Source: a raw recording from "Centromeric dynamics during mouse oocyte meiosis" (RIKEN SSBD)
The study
The collection holds confocal time-lapses of mouse oocytes in meiosis, made to study SUMO, PIAS ligases, Sgo2 and PP2A at centromeres, and centromeric cohesion.

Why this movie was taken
It is one of several recordings of Sgo2+/+ oocytes expressing mNeonGreen-PIAS1(dn)-CENP-C, a dominant-negative (C350S) form of the SUMO ligase PIAS1 fused to CENP-C, which targets it to kinetochores. Oocytes expressing mNeonGreen-CENP-C alone were also filmed, presumably as controls. Left panel: fluorescence, a maximum projection of 21 planes 1.2 µm apart, with the fusion in green and chromosomes (H2B-mCherry) in magenta. Right panel: transmitted light, middle plane only. Each field is 30 µm wide. There are 293 frames about 1.81 min apart, from 0 to 527.8 min; 145 are missing and black. The stage at the first frame is not recorded. Depth is lost in the projection, images are smoothed, contrast is fixed for this movie, and bleaching is uncorrected. Whole-field jumps are probably microscope re-centring.

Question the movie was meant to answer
How do chromosomes and the kinetochore-targeted fusion behave over time during meiosis when dominant-negative PIAS1 is placed at kinetochores? This wording is inferred from the record.

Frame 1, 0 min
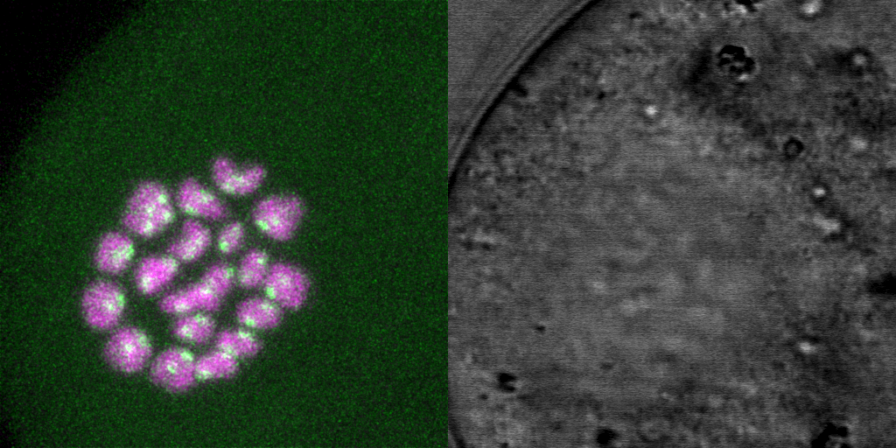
This is a mouse oocyte in meiosis, a large cell that must segregate homologous chromosomes in meiosis I while keeping sister chromatids joined. Mouse oocytes normally form 20 bivalents, each a homologous pair linked by crossovers and arm cohesin, with the two sister kinetochores of each homologue acting together. At anaphase I separase cleaves arm cohesin, while Sgo2 and PP2A protect centromeric cohesin until meiosis II. The CENP-C part of the fusion delivers PIAS1(C350S) to kinetochores, where it probably interferes with local SUMO conjugation; the experiment asks whether chromosome behaviour or centromeric cohesion then changes.

The oocyte is already past nuclear envelope breakdown: the chromosomes are compact and separate, with no nuclear outline around them, and they lie in granule-poor cytoplasm off the cortex. About 18 or 19 H2B bodies can be resolved, some overlapping, which fits 20 bivalents. They form a rounded rosette, with no separated sets, so this is probably prometaphase or metaphase I seen roughly along the spindle axis, though the spindle is unlabelled. The fusion has reached its target, concentrating in small foci, often two or more per chromosome, over a weak cytoplasmic pool. Several outer chromosomes carry foci on their inward faces, as in the prometaphase belt described in other mouse oocytes, but projection makes this tentative.

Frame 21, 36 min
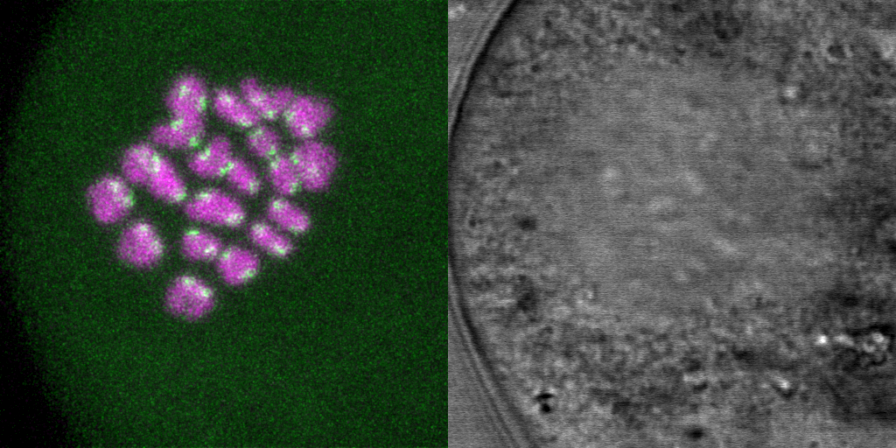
The bivalents are probably being captured and stretched by a spindle that is still organising, so prometaphase I now fits better than metaphase. The rounded rosette keeps its form through about 29 min, then becomes an irregular array by 31 to 36 min without widening; it stays about 18 µm long. Several inner bivalents now lie as short rods roughly parallel to one another, some with fusion foci at or near both ends. That is the geometry expected when homologous kinetochores are pulled toward opposite poles while crossovers and arm cohesin hold the pair together. Outer chromosomes remain rounder, many with foci on their inward faces, suggesting less complete bi-orientation.

The abrupt change of pattern at constant size also fits tilting of the whole spindle, which would expose rods previously seen end-on; projection cannot separate this from true stretching. The chromosomes occupy a broad granule-poor zone, probably the spindle region. No homologue sets have separated, and the fusion stays on kinetochores, so no cohesion defect is evident yet.

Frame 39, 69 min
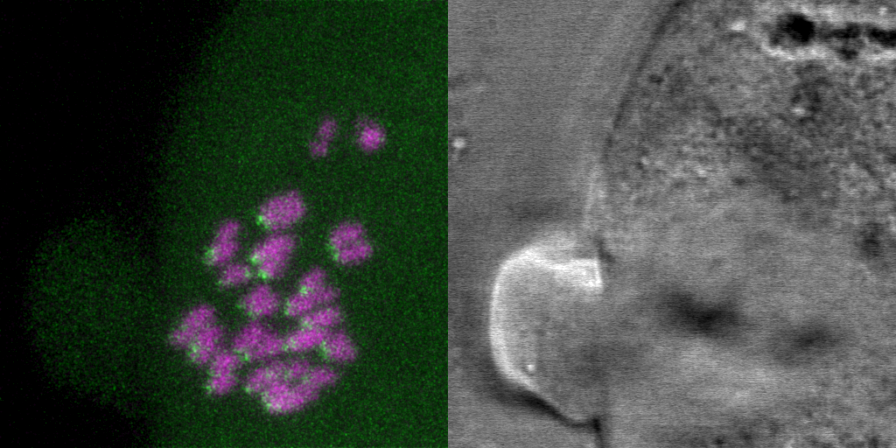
[69 min] The oocyte has probably entered anaphase I, with homologues coming apart and the cortex beginning to push out a polar body. At 63 min the chromosomes still form a compact rosette with no separated sets. Six minutes later they are scattered, and many are short bodies with fusion foci clustered at the end facing a new cortical bulge. Kinetochores leading and arms trailing is what poleward pulling of homologues looks like once separase has cut arm cohesin. Two bodies, with no clear foci, lie well apart from the rest; they may be laggards or part of the opposite set.

The bulge holds cytoplasmic fusion but no chromosomes yet, so a cortical bleb remains possible. The field also shifted, so rotation could contribute to the apparent spreading, and a second full set is not resolved. If this is anaphase, the 36 min oocyte was nearer metaphase than I suggested. Whether sister centromeres stay joined cannot be judged here.

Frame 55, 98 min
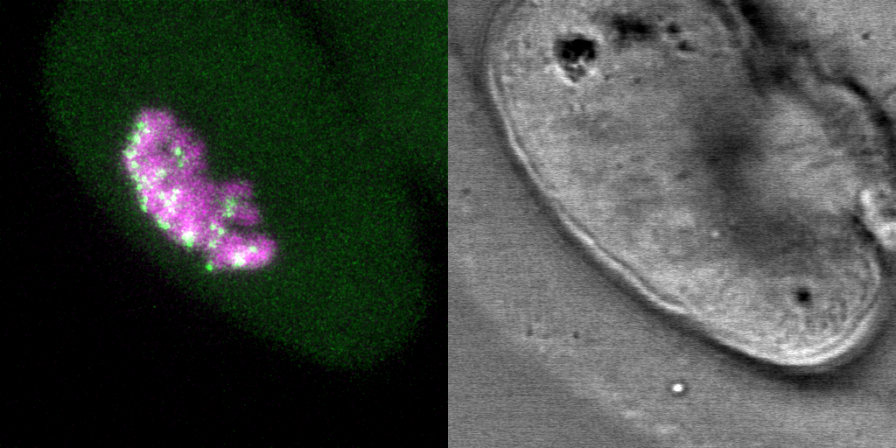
The oocyte has completed the anaphase I separation of homologues and is now in telophase I, partitioning one set into what is probably the first polar body. By 78 min two chromosome groups lie about 20 µm apart, with no visible laggards between them, and at 81 min the opposite set comes into view. The two sets are mirror images: fusion foci lie toward the outer, poleward side of each, while chromosome arms trail toward the other group. Kinetochores leading at both poles supports separase cleavage of arm cohesin and makes the two lone bodies at 69 min more likely part of the opposite set. A furrow already indents the cell between the sets at 78 to 81 min.

By 92 to 98 min the nearer set has packed into a curved mass beside the cortex of an elongated lobe, while a deep cleft lies on the lobe's inner side, probably the same cytokinetic furrow. The other set is now out of view.

The chromatin stays compact, and the fusion remains on centromeres, many facing the outer cortex. Sharper foci at 98 min may reflect focus or crowding, and overlap still prevents judging sister centromere cohesion.

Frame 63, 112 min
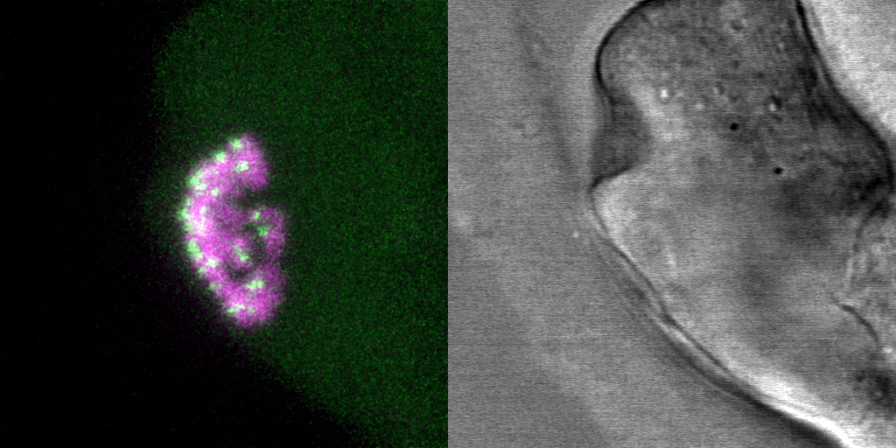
The oocyte holds this homologue set condensed and close to the cortex while the nearby surface keeps changing shape, fitting late telophase I. A gap opens in the chromosome mass by 99 min, within one frame interval, and the mass then stays an open crescent to 112 min. The abrupt onset suggests rotation of a curved or ring-like set, perhaps with slight loosening, rather than new segregation. No nuclear outline or H2B spreading appears; oocytes normally pass from meiosis I to II without rebuilding an interphase nucleus.

The fusion stays on centromeres, most still along the cortex-facing rim. Several inner chromosomes carry adjacent foci, compatible with sister centromeres lying together, but projection cannot prove cohesion.

A small cortical notch beside the chromosomes at 107 min is deeper by 112 min, where granular cytoplasm meets the clearer chromosome zone. It could be furrow ingression or local cortical contraction, and a shifted focal plane may exaggerate it. Because the cytoplasm beside the set now looks broad, my assignment of this set to the polar body is less secure.

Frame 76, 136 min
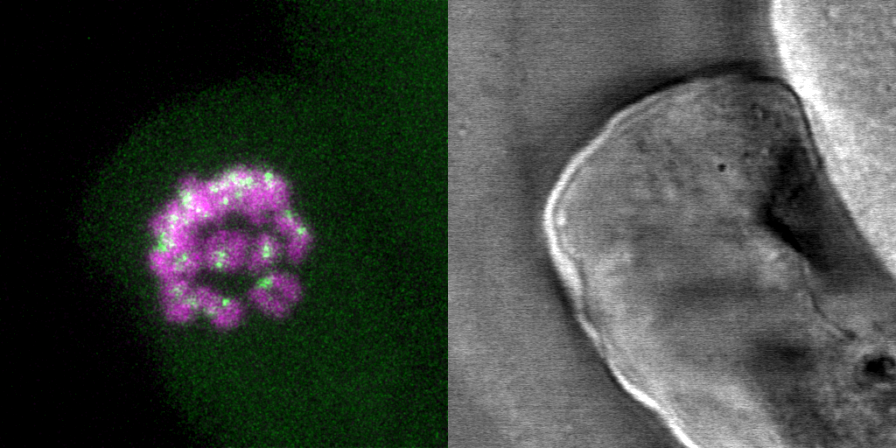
The homologue set stays condensed and seems to have turned toward the viewer as the oocyte finishes its first division. Between 116 and 128 min the crescent, about 7 by 13 µm, becomes a ring about 11 µm across with chromosomes inside. Such a broad change with no poleward movement fits rotation of a curved plate. Gaps still widen slightly by 136 min, so mild loosening, perhaps as anaphase microtubules disassemble, may add to it.

Individual chromosomes are now easier to follow. Several carry closely spaced fusion foci, and no chromosome visibly splits, which is compatible with sister centromeres remaining joined, though projection cannot prove it.

The lobe surface has rounded and the notch has gone by 128 min, so that notch was probably transient cortical contraction, not the cytokinetic furrow. A thin boundary and dark cleft on the lobe's inner side are clearer at 132 to 136 min, probably membrane separating it from the granular oocyte. This restores support for a first polar body, but completed abscission is not shown.

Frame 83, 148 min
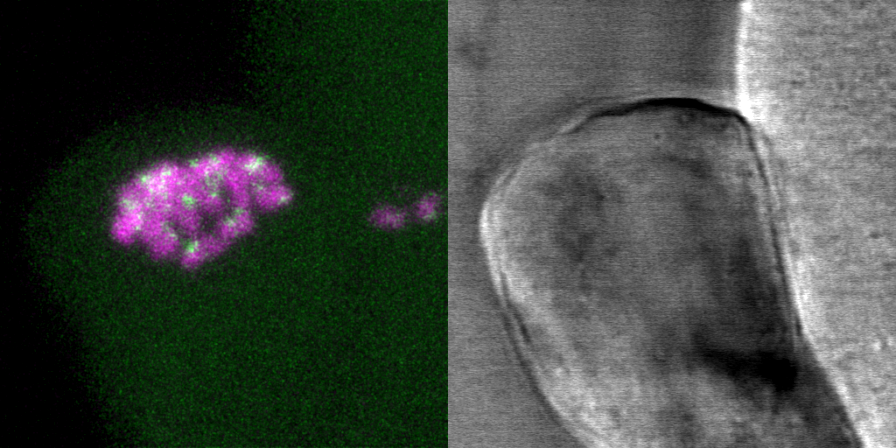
The homologue set stays condensed after the first division, and by 146 min the open ring has become a packed plate about 12 by 6.5 µm. Its long axis is kept while the other shortens, and at 148 min it reopens to about 8 µm with a central gap, so a turning ring-like set explains this better than real compaction. Early gathering by meiosis II microtubules is also possible. The fusion stays in discrete centromeric foci, with no obvious splitting of chromosomes.

Two small H2B bodies now come into view about 6 µm beyond the plate's edge, because the whole field shifted. They are probably the near edge of the sister set rather than new laggards. A paired, membrane-like boundary between the lobe and the adjoining large cell is clearer, and the bodies project beyond it, over that cell. This favours a polar body beside the oocyte, but their depth is unknown and the lobe's far end is out of view, so abscission remains unproven.

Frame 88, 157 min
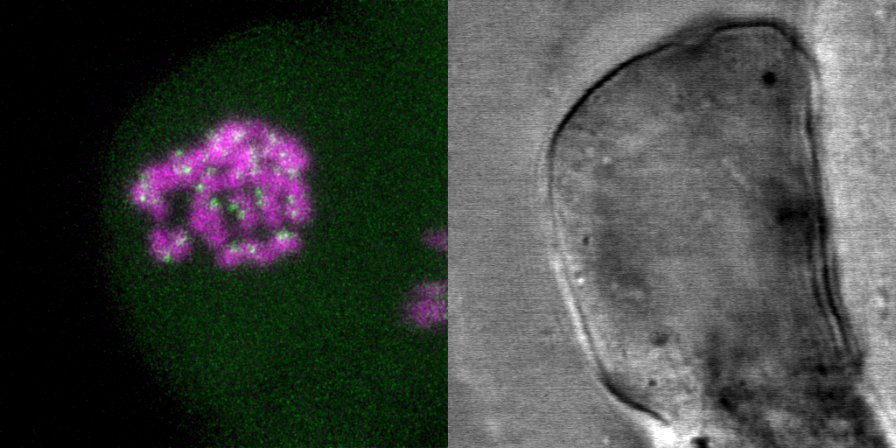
The polar-body homologue set is tumbling within its cytoplasm, still condensed. Between 148 and 152 min the plate opens into a crescent about 12 µm across, its gap facing the adjoining large cell. By 155 min it is a narrow bar about 12 by 5.5 µm, and by 157 min it is broad again with a gap facing the outer cortex. If this is the same gap, the plate has flipped through an edge-on view. The lobe outline changes less, so the set probably turns inside it, moved by cytoplasmic flow or by remnant or new microtubules; weak spindle anchorage could explain such freedom.

The fusion stays in discrete centromeric foci, often closely paired, with no clear chromatid separation or nuclear re-formation.

The sister-set bodies remain beyond the paired boundary. The lobe's outer surface now curves inward at its base beside granular cytoplasm, strengthening the polar-body assignment, but abscission is still unproven.

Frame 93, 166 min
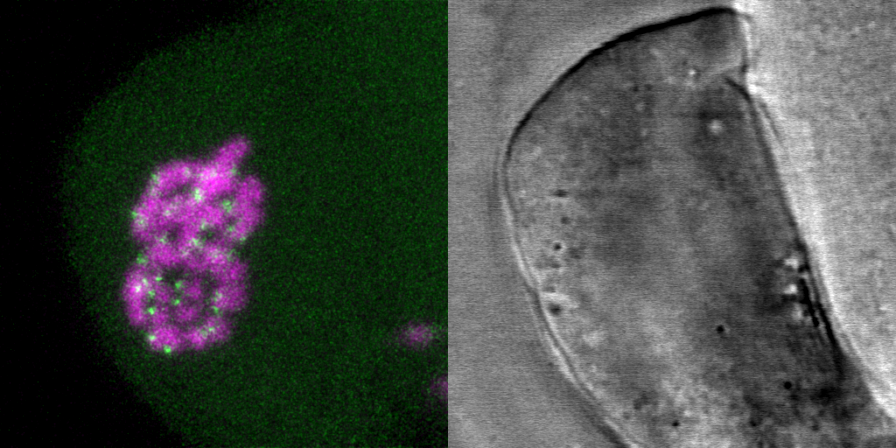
The homologue set is rearranging internally as well as turning, because a rigid plate cannot pass through these shapes. At 159 min the chromosomes form an arc about 12 µm across, with small bodies in its opening. By 161 min the set is two-lobed, and by 166 min it is two touching rosettes, about 14 µm long overall. My flipping-plate explanation at 157 min was therefore incomplete.

Many fusion foci in the more open rosette lie inside its chromosome ring, and one chromosome extends an arm without a clear focus outward from the other. Centromeres in, arms out suggests microtubules gathering chromosomes around two centres, perhaps as a new spindle assembles; a hinging, loosened ring is the alternative. The rosettes remain joined, without trailing arms, so this is not evidence that sister chromatids have separated.

Up to four bodies of the probable sister set appear at 161 min. The lobe remains broadly continuous toward the granular cytoplasm, so its polar-body identity is still uncertain.

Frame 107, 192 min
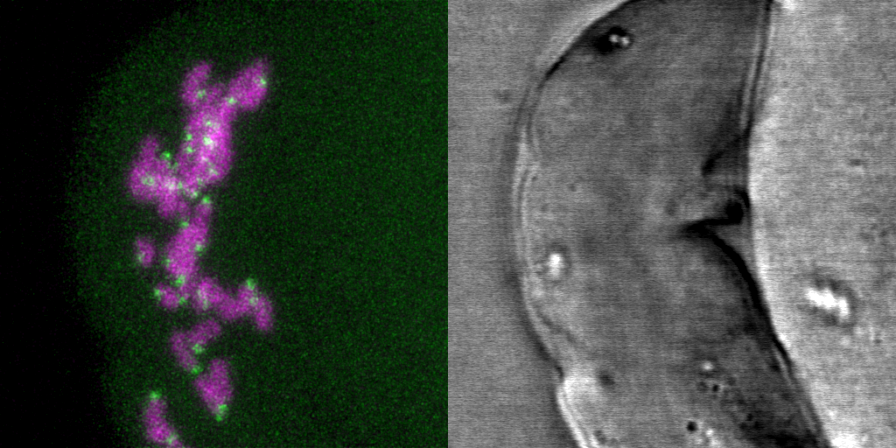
The homologue set is dispersing along the lobe rather than settling into a metaphase II plate. Its two rosettes draw out into a still largely connected ladder about 18 µm long by 179 min. By 192 min the chromosomes form a ragged line at least 26 µm long that breaks into clumps and isolated bodies. Rotation alone would not open these gaps, so chromosomes are probably being pulled or carried apart, by a poorly focused spindle or by flow in a contracting cell. The spread is slow and lacks two clear opposing groups, unlike normal anaphase.

The fusion stays on centromeres. One small body carries a single resolved focus and could be a lone chromatid, so weakened sister cohesion is now possible, but others may be intact dyads whose foci overlap.

A sharp cleft about 4 µm deep now folds into the lobe's inner side, roughly level with a thin stretch of the chromosome line. It could be a furrow of an attempted further division or strong cortical contraction. My two-centre spindle idea is weakened: the set did not stay gathered.

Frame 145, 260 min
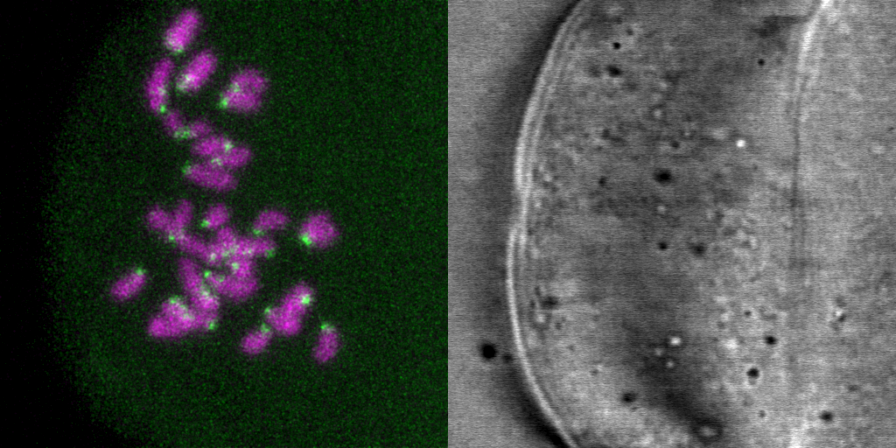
The chromosome set has come apart into individual condensed bodies, and some are probably single chromatids that have lost centromeric cohesion. Separate short rods are present by 213 min. At 240 min four isolated rods each carry one resolved fusion focus near an end and hold about one-fortieth of the set's H2B signal, the share expected of an average chromatid. Before anaphase only one resolved bivalent was that small relative to the mean, so these are unlikely all to be small dyads, though projection can hide a second focus.

The cortex keeps contracting. The deep inner cleft has largely relaxed by 213 min, but at 244 to 255 min an outer notch and an inner fold appear on opposite sides of the lobe, while chromosomes lie in groups spread over about 30 µm. Both have gone by 260 min, so transient contraction, or a furrow that regressed, is likelier than a further division.

Between 257 and 260 min many chromosomes gather into a rosette with foci inside and arms outward. Nearby outliers and a trailing file mostly have their centromeric ends toward it. This fits microtubules converging in an aster-like or poorly bipolar meiosis II spindle, though the relaxing lobe may also let the groups mingle; no metaphase plate forms.

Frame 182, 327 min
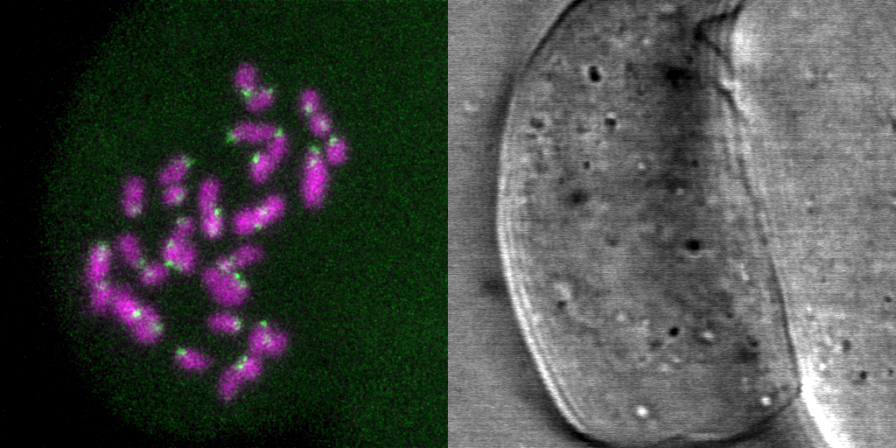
The microtubules in this cell repeatedly fail to hold the chromosomes around a common centre. The 260 min rosette has dispersed by 266 min, and at 282 min the chromosomes are scattered over about 21 µm. By 287 min they are drawn into one clump about 16 µm across. By 318 min they are spread again around a dense cluster with many fusion foci inside it, and by 327 min this has gone too. The aster-like organisation I proposed at 260 min is therefore brief but recurs, and no plate or opposing groups form. Cytoplasmic flow may move the chromosomes as much as spindle forces.

Several pairs of bodies meet at clustered fusion foci, as expected of dyads held at their centromeres. At 313 and 318 min, however, five isolated rods each show one focus and hold about one-fortieth of the set's H2B signal. That is more chromatid-sized bodies than small dyads would supply, so partial sister separation is likely, although an unresolved second focus cannot be excluded.

At 275 to 282 min the lobe shows a closed outline, including the flank toward its larger neighbour, and at 282 min all visible bodies lie within or at its edge. This strongly favours a separate polar body and makes sister-set contamination less likely. Scattering there cannot by itself be attributed to the PIAS1 mutant.

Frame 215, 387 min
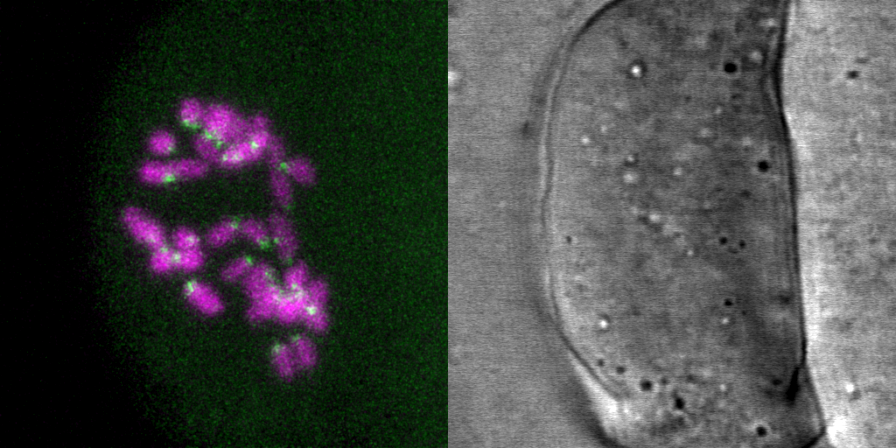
The chromosomes gather, disperse and gather again, probably through weak microtubule pulling, into loose clumps rather than one metaphase plate. At 347 min they lie in strings spread over at least 24 µm. By 352 to 360 min they have closed to about 18 µm, by 378 min they are strung out over at least 26 µm, and by 387 min the whole array spans about 20 µm, with two dense clumps about 12 µm apart joined by a chain of chromosomes. Fusion foci are concentrated inside the lower clump, and a neighbouring pair has its centromeric ends toward it, as when a focused microtubule array pulls kinetochores inward. Two clumps could suggest segregation, but the connecting chain and lack of a preceding plate argue against ordered anaphase II; flow or rotation may contribute.

Mouse chromosomes are telocentric, so a rod with its focus in the middle is probably a dyad with splayed arms. Such rods persist at 387 min, and at 347 min two bodies were bridged by fusion foci across a narrow gap, compatible with stretched sister centromeres. Some cohesion therefore probably survives; single-ended rods keep partial loss possible.

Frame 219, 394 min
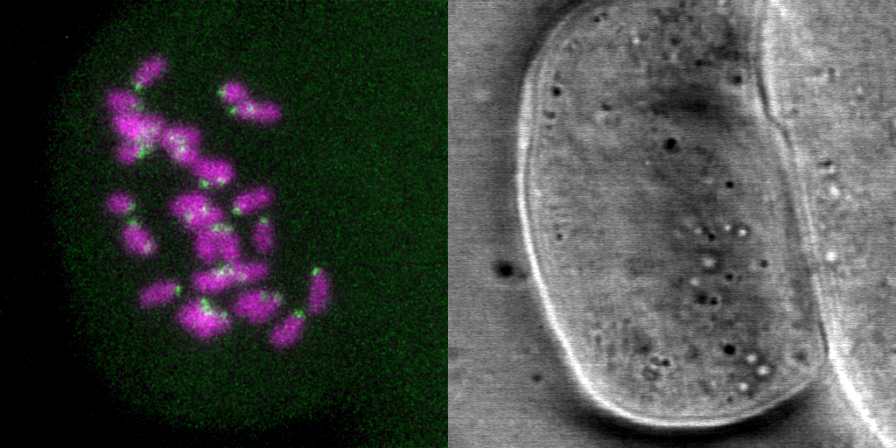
The gathering seen at 387 min collapses within minutes, so the microtubules here are not holding a stable array. By 390 min the two clumps have merged into a loose ring about 13 µm across. By 392 min the ring is breaking up, and at 394 min the chromosomes are strewn over about 20 µm, with centromeric ends in no common direction. Meanwhile the membrane beside the neighbouring cell folds sharply inward, deepest around 392 min, then largely relaxes as the granules shift. Cortical contractions are probably stirring the cytoplasm and carrying loosely anchored chromosomes, though weak spindle pulling may contribute.

At 394 min one long rod carries foci mid-length, and one two-lobed body carries them at its shared end, both fitting joined sisters. Three isolated thin rods with a single resolved focus hold about one-fortieth of the set's H2B signal or less, fitting lone chromatids. The set therefore probably mixes dyads and separated sisters. About 20 to 22 bodies are resolved, but many overlap, so the count cannot decide between them.

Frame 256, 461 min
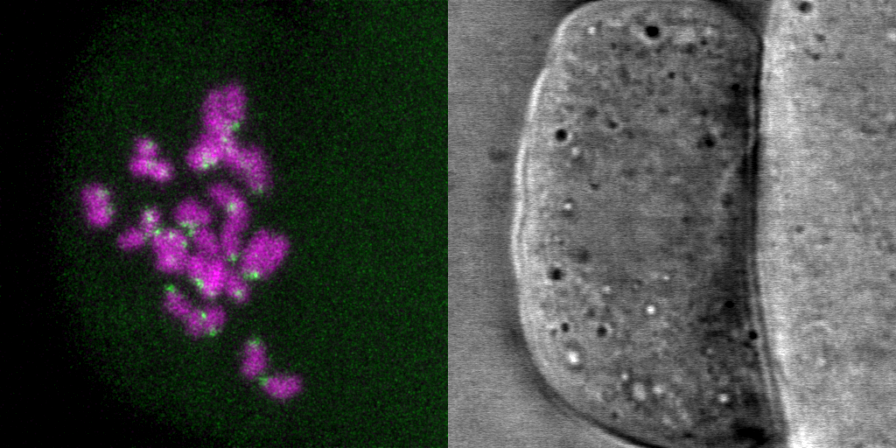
The chromosome set, probably in the polar body, keeps cycling between gathering and dispersal, so whatever microtubules remain still cannot sustain a bipolar array. By 405 min the chromosomes close into a loose array about 17 µm across, with many rods roughly parallel, and at 412 min they form a ring about 15 µm across. By 416 min this has opened into two unequal clusters joined by stragglers. The set is most extended at 419 to 421 min, as a broken file about 28 µm long, and still spans about 26 µm at 439 min. Most have regathered by 461 min into a clumped array about 17 µm long, with two bodies left outside. The two clusters were not anaphase II, because no plate preceded them and they dissolved again.

The membrane beside the neighbour folds sharply at 416 min and is still indented at 419 to 421 min, so contraction could help start the spread. By 439 min that boundary is smooth while the file remains long, so contraction alone does not keep it extended; slower flow or unbalanced microtubule pulling probably contributes.

The chromatin stays condensed, as expected if M-phase kinase activity persists. The fusion remains in centromeric foci, some paired and some single at rod ends. With greater clumping at 461 min, sister cohesion cannot be judged better than before.

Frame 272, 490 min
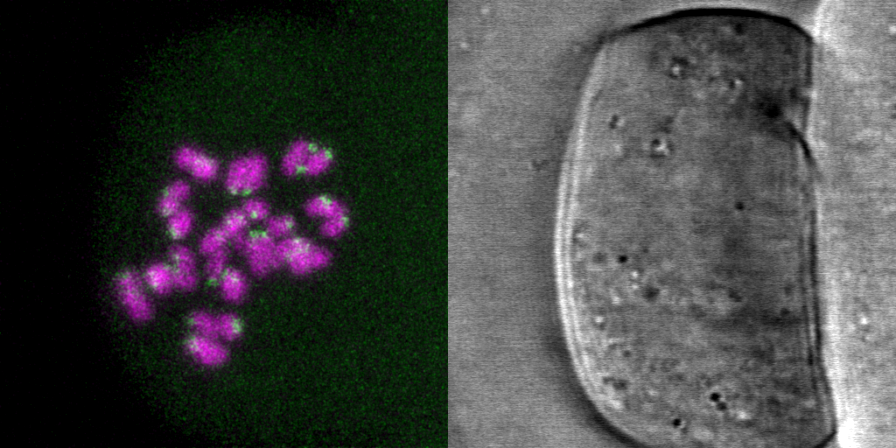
The chromosome set, probably in the polar body, goes through another rearrangement without ever forming a plate, so any microtubule array here remains unable to bi-orient it. By 466 min most chromosomes lie in a branched, connected array. By 475 min this has opened into a dense clump and a looser group with several isolated bodies, and by 479 min the set is spread over about 23 µm. It then draws together, tightest at 486 min at about 15 µm across, and by 490 min lies over about 17 µm, mostly as separate bodies around a small central cluster. The 475 min split was therefore not anaphase II.

The cell surface is smooth at 479 min, when dispersal is greatest, again arguing that strong contraction is not required to spread the set. A small fold beside the neighbouring cell is present at 472 min, and a clearer one from 483 to 490 min, while the chromosomes are compact; contraction may even help push them together. Slow flow or unbalanced microtubule pulling remains likelier as the cause of dispersal.

Fusion foci persist on condensed chromatin. One oval body at 490 min carries two adjacent foci at one end, fitting a dyad with joined sisters, whereas small single-focus bodies at 475 min could be lone chromatids. Partial cohesion loss stays unresolved.

